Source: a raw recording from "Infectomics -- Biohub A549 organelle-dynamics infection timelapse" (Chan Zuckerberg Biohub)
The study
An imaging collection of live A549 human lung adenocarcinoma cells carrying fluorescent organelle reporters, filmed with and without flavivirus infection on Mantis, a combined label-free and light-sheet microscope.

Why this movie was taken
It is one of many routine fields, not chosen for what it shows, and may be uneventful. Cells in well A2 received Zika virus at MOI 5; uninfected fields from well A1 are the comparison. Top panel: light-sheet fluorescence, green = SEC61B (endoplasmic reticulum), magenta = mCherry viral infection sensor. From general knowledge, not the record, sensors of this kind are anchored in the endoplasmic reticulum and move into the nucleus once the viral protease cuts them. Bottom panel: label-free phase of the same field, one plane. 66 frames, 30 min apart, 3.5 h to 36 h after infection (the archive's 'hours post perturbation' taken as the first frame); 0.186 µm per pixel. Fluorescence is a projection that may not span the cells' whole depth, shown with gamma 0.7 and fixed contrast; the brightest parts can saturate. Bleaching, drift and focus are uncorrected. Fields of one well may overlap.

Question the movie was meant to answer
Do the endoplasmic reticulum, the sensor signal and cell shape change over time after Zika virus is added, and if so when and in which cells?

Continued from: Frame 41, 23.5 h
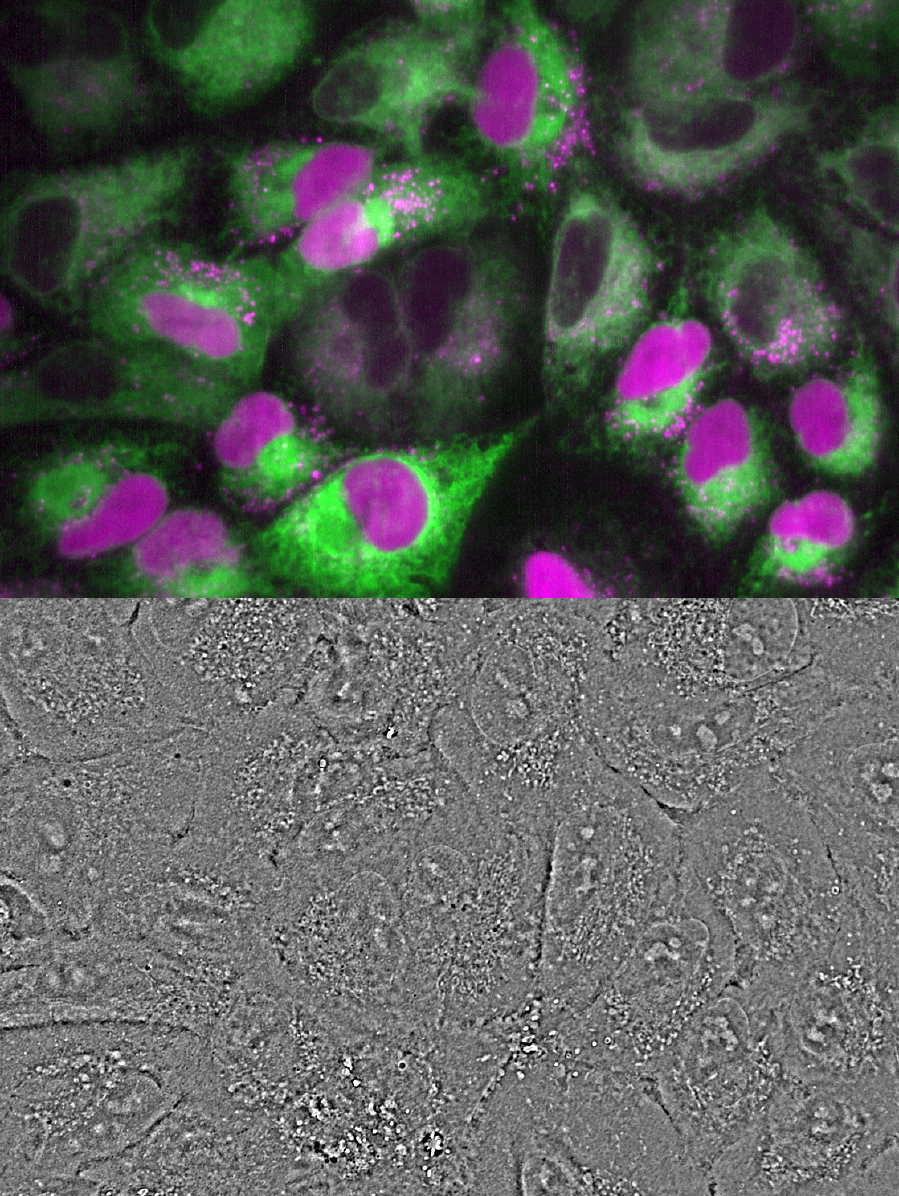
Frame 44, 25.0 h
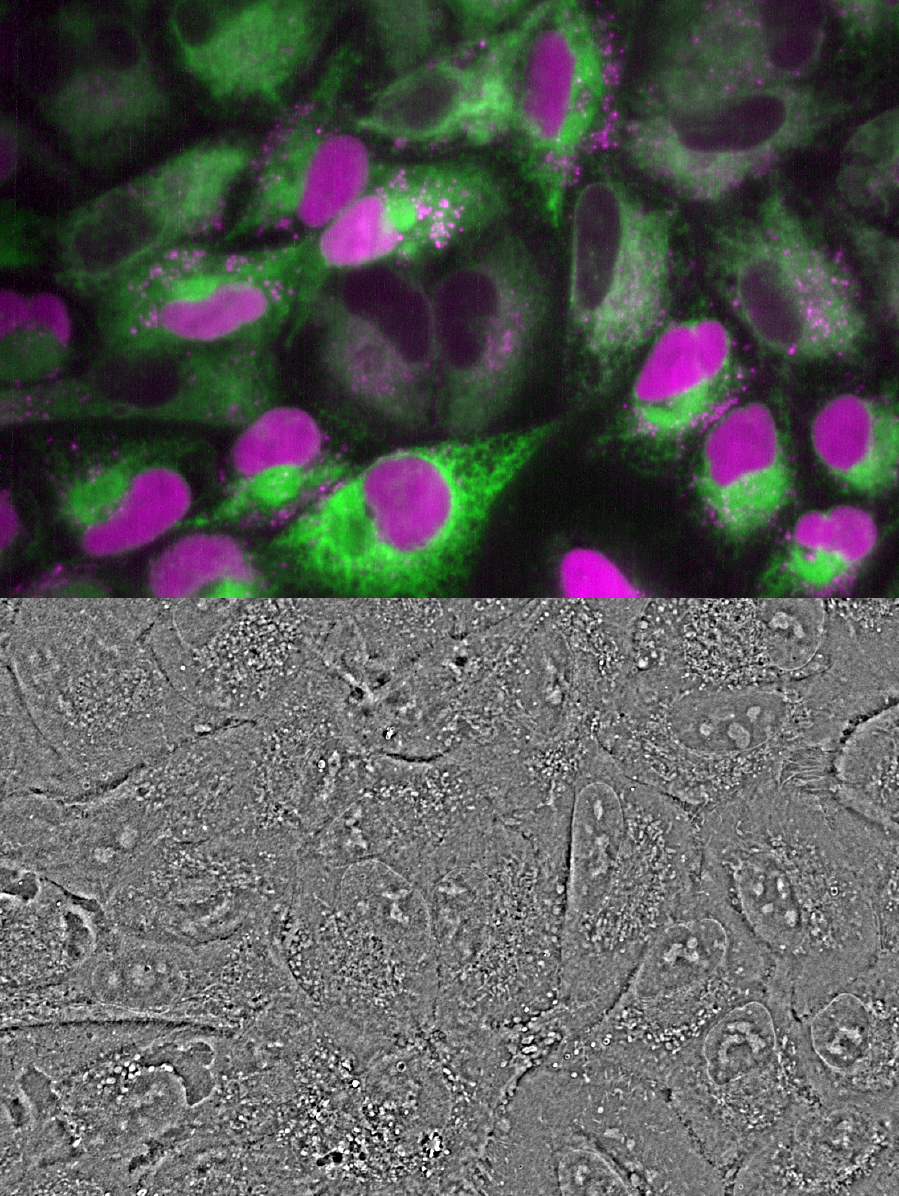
A sensor-dark cell at the upper right edge appears to be entering mitosis, the first since about 16 h. Its nucleus is still intact at 24.5 h; by 25.0 h it has drawn in behind a thick refractile border with radial retraction fibres and its nucleus is no longer clearly outlined. Again the rounding cell lacks detectable cleavage, but one more case still cannot show that infection blocks division.

In the right-hand dark cell, the clustered puncta scatter by 24.0 h, so that gathering was reversible transport, not an early infection sign. The central pair stay dark, although the left nucleus changes from waisted to deeply indented.

Positive cells keep dense ER beside their nuclei, and the patch in the upper central cell becomes more compact. The left-edge and lower-left positive cells now border smooth, sharply outlined clear areas in phase, mostly outside their ER-rich bodies. These could be retraction gaps or large vacuoles; neither cell has collapsed.

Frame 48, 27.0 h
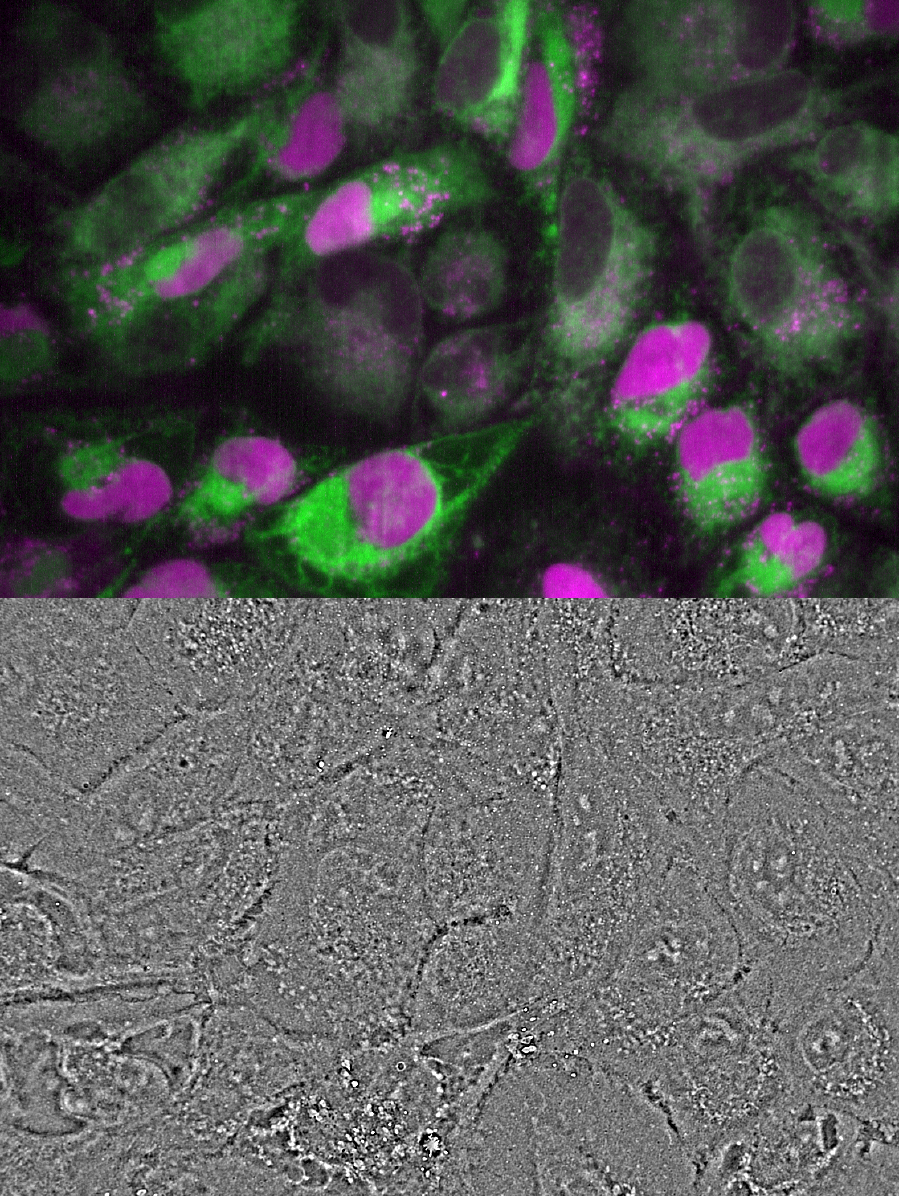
The right cell of the sensor-dark central pair divides, so cells without detectable cleavage still cycle 27 h after virus was added. Its nuclear outline breaks into irregular dark areas by 26.0 h. By 26.5 h it is rounded behind a refractile border, with SEC61B and sensor puncta excluded from the chromosomes, and by 27.0 h it is two compact daughters with clustered puncta. Its earlier nuclear lobing evidently did not prevent division. Its left partner stays indented and dark. The upper-right-edge cell has also left mitosis: it has flattened and SEC61B encloses a small nucleus, though only one likely daughter is in view.

In the brightest lower-central positive cell, the mass beside the nucleus stays dense while the even mesh in its long arm thins to sparse strands and a bright edge. A narrow, sharply outlined clear area opens in the same arm in phase by 26.5 to 27.0 h, so a fluid pocket may be pushing the mesh aside. ER drawn toward the nucleus is the alternative, since the outer network is reported to become sparser in Zika-infected cells (PMC10754076). The two upper positive cells' nuclei separate again, so infected-looking cells remain motile.

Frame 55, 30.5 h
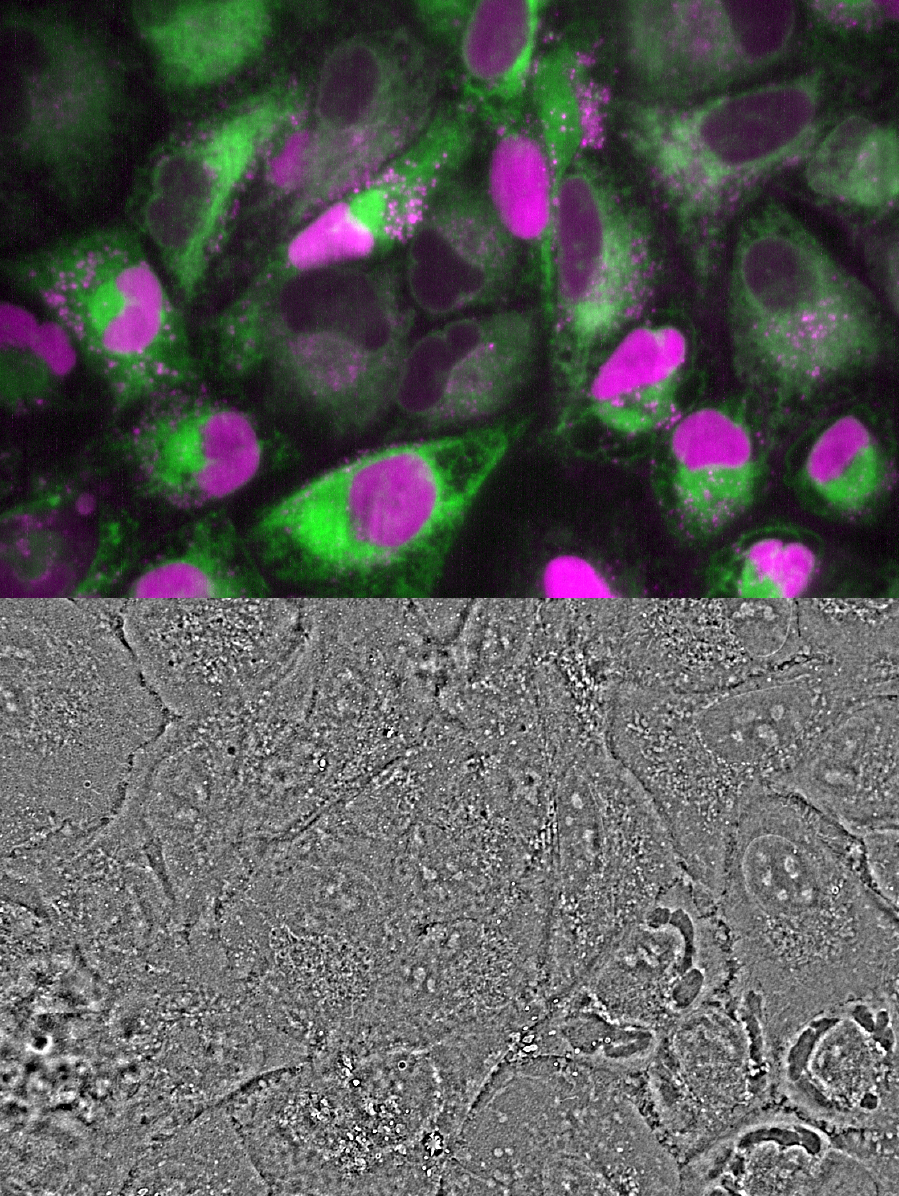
Infected-looking cells are now beginning to die and detach. The sensor-positive lower-left cell, with clear areas at its border since 25 h, still has a bright nucleus at 29.5 h; by 30.0 h that signal is gone entirely and a coarse mass lies nearby. It is the first positive cell seen to collapse, consistent with viral killing. A dim, sensor-dark cell beside the left-hand positive cell died first: flat at 28.5 h, by 29.0 h it has lost its ER outline and a coarse refractile mass lies there, which then drifts leftward. So death is not confined to cells with detectable cleavage.

Similar sharp, thick borders form in phase around several right-hand positive cells, while the flat, sensor-dark neighbour above lacks them. They could be retracting edges or vacuoles, which Zika induces in other cells (PMC6971992). The clear pocket in the arm of the brightest lower-central cell is sharp from 27.5 to 28.5 h and gone by 30.0 h as its peripheral mesh refills, so such a pocket can be reversible.

Protease activity reaches the top central nucleus by 29.5 h. Sensor also starts to climb in the long-dark nucleus just right of the central group, one of the 16.5 h daughters, whereas the newly divided daughters rebuild sensor-dark, now indented nuclei.

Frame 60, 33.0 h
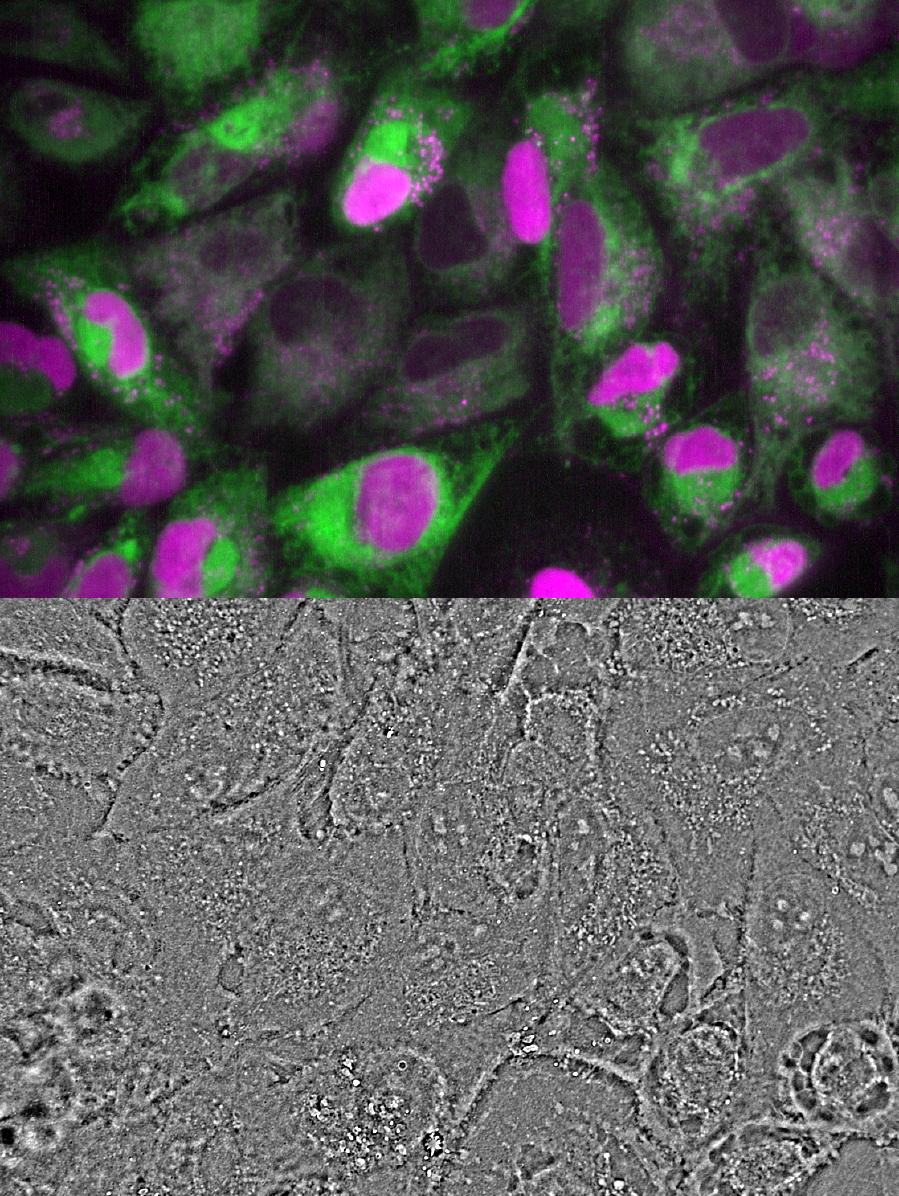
Division and viral takeover still proceed side by side. Both daughters of the sensor-dark cell that divided at 16.5 h are now turning positive: the elongated nucleus right of the central group and the upper-right nucleus carry over twice their 28 h sensor signal, while the indented dark nucleus at centre stays at baseline. Cells can therefore become positive half a day or more after dividing, either from slow or late infection or because cleavage was too weak to see before.

A flat, sensor-dark cell at the upper left edge probably divides: by 32.5 h it has rounded behind a thick border with long retraction fibres, and by 33.0 h two smaller cells lie there. The central sensor patch in the lower one resembles the clustered puncta of earlier daughters, so it is not clear cleavage.

The upper central positive cell draws in its long body, and its wedge-shaped nucleus becomes a compact oval capped by dense ER. At left, a positive nucleus curves further around its ER ball, supporting crowding by replication-related membranes, yet the indented dark nucleus at centre smooths without gaining sensor.

The right-hand positive cells remain intact. Clear pockets surround the far-right one, separated by spokes; thin SEC61B strands outside its main ER suggest vacuoles more than empty gaps, though retraction fibres remain possible.

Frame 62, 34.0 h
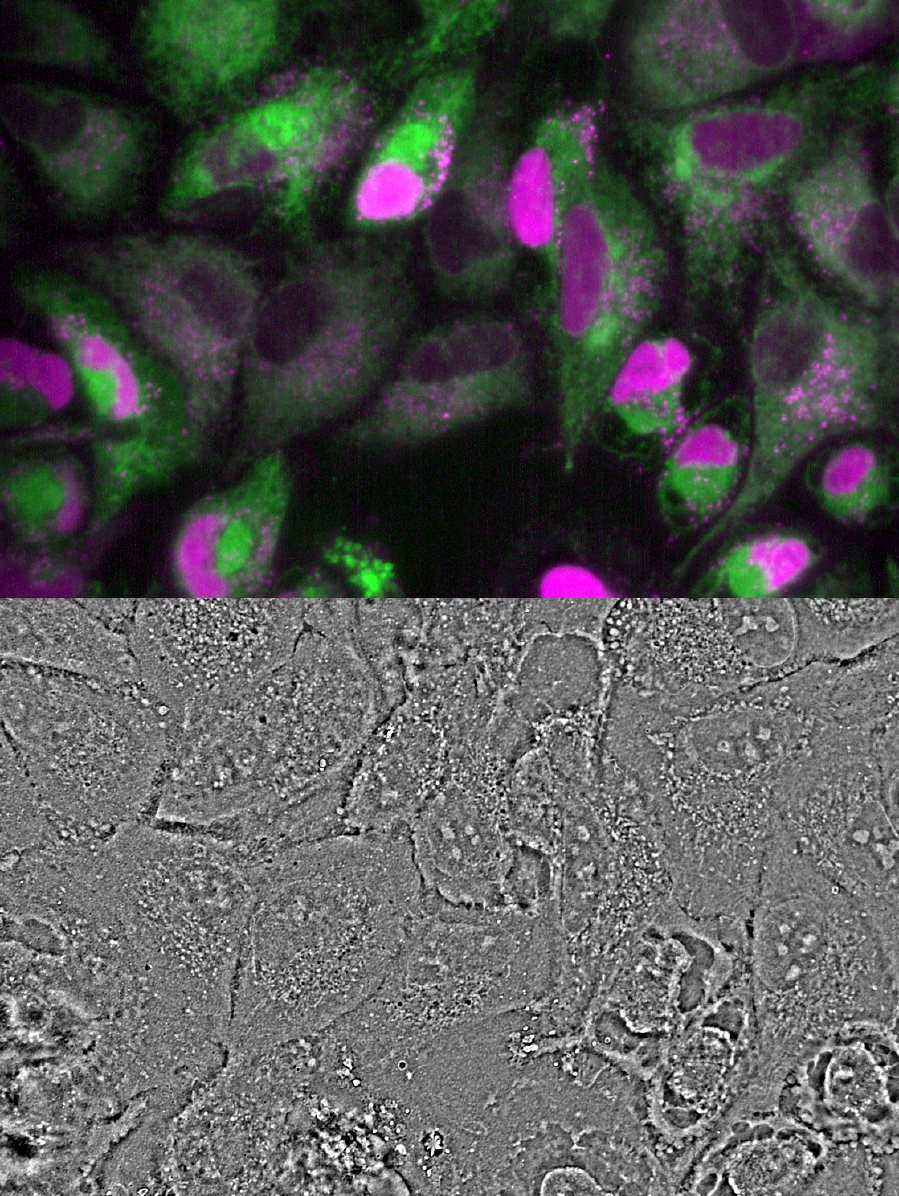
The brightest lower-central positive cell, with cleaved sensor in its nucleus since midway through the movie, dies abruptly. At 33.5 h it is still spread, with an intact oval nucleus and dense ER. By 34.0 h its nuclear sensor and ER mesh are gone, leaving beaded SEC61B fragments beside a coarse refractile mass in phase. Losing both signals within half an hour suggests membrane rupture that released soluble mCherry, though rapid apoptosis with detachment is possible. As the second collapse of a clearly positive cell, it strengthens the case for viral killing.

A lower-left positive cell rounds up as its nucleus becomes a thin sensor crescent around an ER ball, perhaps through further crowding or a change in orientation. Thin SEC61B strands now loop around clear pockets in the right-hand positive cells, favouring vacuoles over retraction gaps.

The upper-left daughter spreads and its central sensor patch scatters into puncta around a dark nucleus, confirming that the patch was not cleavage.

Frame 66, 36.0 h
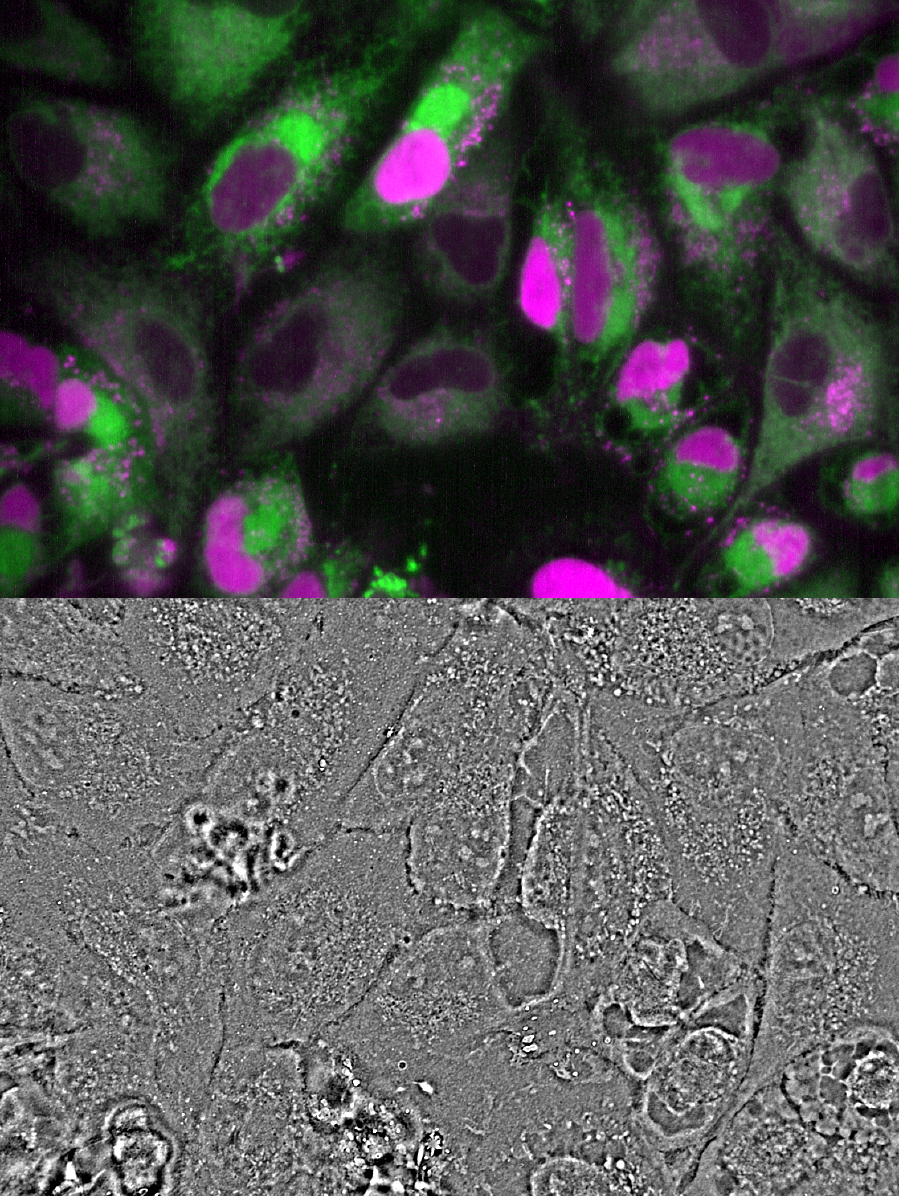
Death again reaches a cell without clear cleavage, while ER condensation spreads. The dim, sensor-dark cell beneath the bright upper-left cell is flat with an intact nucleus at 34.5 h. By 35.0 h it is a cluster of refractile blebs enclosing a few faint sensor-filled bodies, and these shrink to scraps by 36.0 h. That packaging suggests apoptosis. Low sensor expression could hide infection, or it may be a bystander.

The bright neighbour above gains an evenly sensor-filled nucleus as its loose ER gathers into a compact ball, suggesting newly detectable protease activity, though ER moving off the nucleus contributes. ER also condenses under the upper-right positive nucleus, and beside its sister's nucleus near the centre. A positive cell next to that sister shrinks away from a thin outline, leaving large clear pockets crossed by faint SEC61B strands, so pockets are no longer limited to the right-hand cells; retraction and vacuoles both remain possible. At left, a crescent nucleus becomes a compact oval beside its ER ball, so indentation is partly a matter of orientation or position.

The dark central cells keep loose ER. By 36 h, the end of the movie, takeover remains strikingly asynchronous: cleavage, ER condensation and collapse coexist with spread, sensor-dark cells.

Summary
Zika virus translates and replicates its genome on the ER, and its protease can cut the ER-anchored sensor so that mCherry enters nuclei. From 3.5 to 12 h, these A549 cells keep a perinuclear ER with a peripheral mesh, and several divide. SEC61B clears from the chromosomes and encloses new nuclei within about an hour of rounding. Nuclear sensor first rises clearly in some cells at 12.5–14 h, consistent with protease activity, then strengthens and appears in more cells through 36 h, often in both sisters of a division. A few dense ER patches appear by 14 h. From about 20 h, many positive cells gather ER into compact masses against flattened or indented nuclei, resembling the perinuclear replication compartments of Zika-infected cells elsewhere (PMC10754076), yet they stay spread and motile. Clear, sharply bordered pockets appear from about 24–25 h, become prominent at right after 29 h and reach a central cell by the end. Two clearly positive cells collapse, at 30 and 34 h. Sensor-dark cells also die, at 19, 29 and 35 h, while other dark cells divide as late as about 33 h.

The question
Yes for all three features, but asynchronously. Sensor enters nuclei from 12.5–14 h in the left-hand, upper central and lower-right cells, and in the brightest cell over 12–16 h; 15.5 h shows positive and dark nuclei together. Two sisters born at 16.5 h turn positive only after about 29 h. ER condensation follows mainly from 20 h in positive cells and is clear at 25 and 36 h. Shape changes are less specific: early rounding is mitotic, nuclear lobing also occurs in dark cells, and infection-associated pockets and collapse come at 24–36 h. Several central cells remain dark, with loose ER, at 36 h. Three uninfected fields sampled over the same hours keep dark nuclei and loose ER, carry similar sensor puncta, and still divide, without the coarse refractile remains that build up late in infected fields; another infected field shows the same sensor entry and ER balls. This supports attribution to Zika, although the wells differ and no viral stain was made. Dark cells may be uninfected, delayed or poor sensor expressers.

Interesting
1. Every clear division after 14 h involved a sensor-dark cell, yet many positive cells descend from mothers that divided after virus was added. Sisters from the 6.5, 11.5 and 16.5 h divisions turned positive close together, at about 14, 17 and 30 h. Mothers may pass on infection before cleavage is visible, or sisters may share susceptibility. Any block to mitosis would then act only late; Zika disturbs mitosis in neural progenitors (PMC5180086). Confidence is low because divisions are few. Tracking many lineages with a cell-cycle reporter, then staining for viral envelope or NS3, would separate these.

2. Dense ER masses often fit into curved, positive nuclei, and nuclear shape can recover. Soft crowding by a replication-related membrane mass could cause this. The association is fairly sure, the cause uncertain, since dark nuclei also indent. Perinuclear gathering of Zika's ER clusters was reported to persist without microtubules or actin (PMC10754076), so transport to the centrosome is not needed to explain it. NS3 or double-stranded RNA staining and electron microscopy would test it.

3. Clear pockets surround the right-hand positive cells and later a central one, crossed by SEC61B strands, and these cells survive to 36 h; a pocket in the brightest cell opened by 27 h and closed by 30 h. They could be ER-derived vacuoles, which precede paraptosis-like death in other Zika-infected cells (PMC6971992), or retraction gaps between fibres. Vacuoles seem moderately likely. Plasma-membrane and ER-lumen markers in three-dimensional imaging would identify them, and a membrane-impermeant dye with a caspase reporter would show whether and how such cells die.

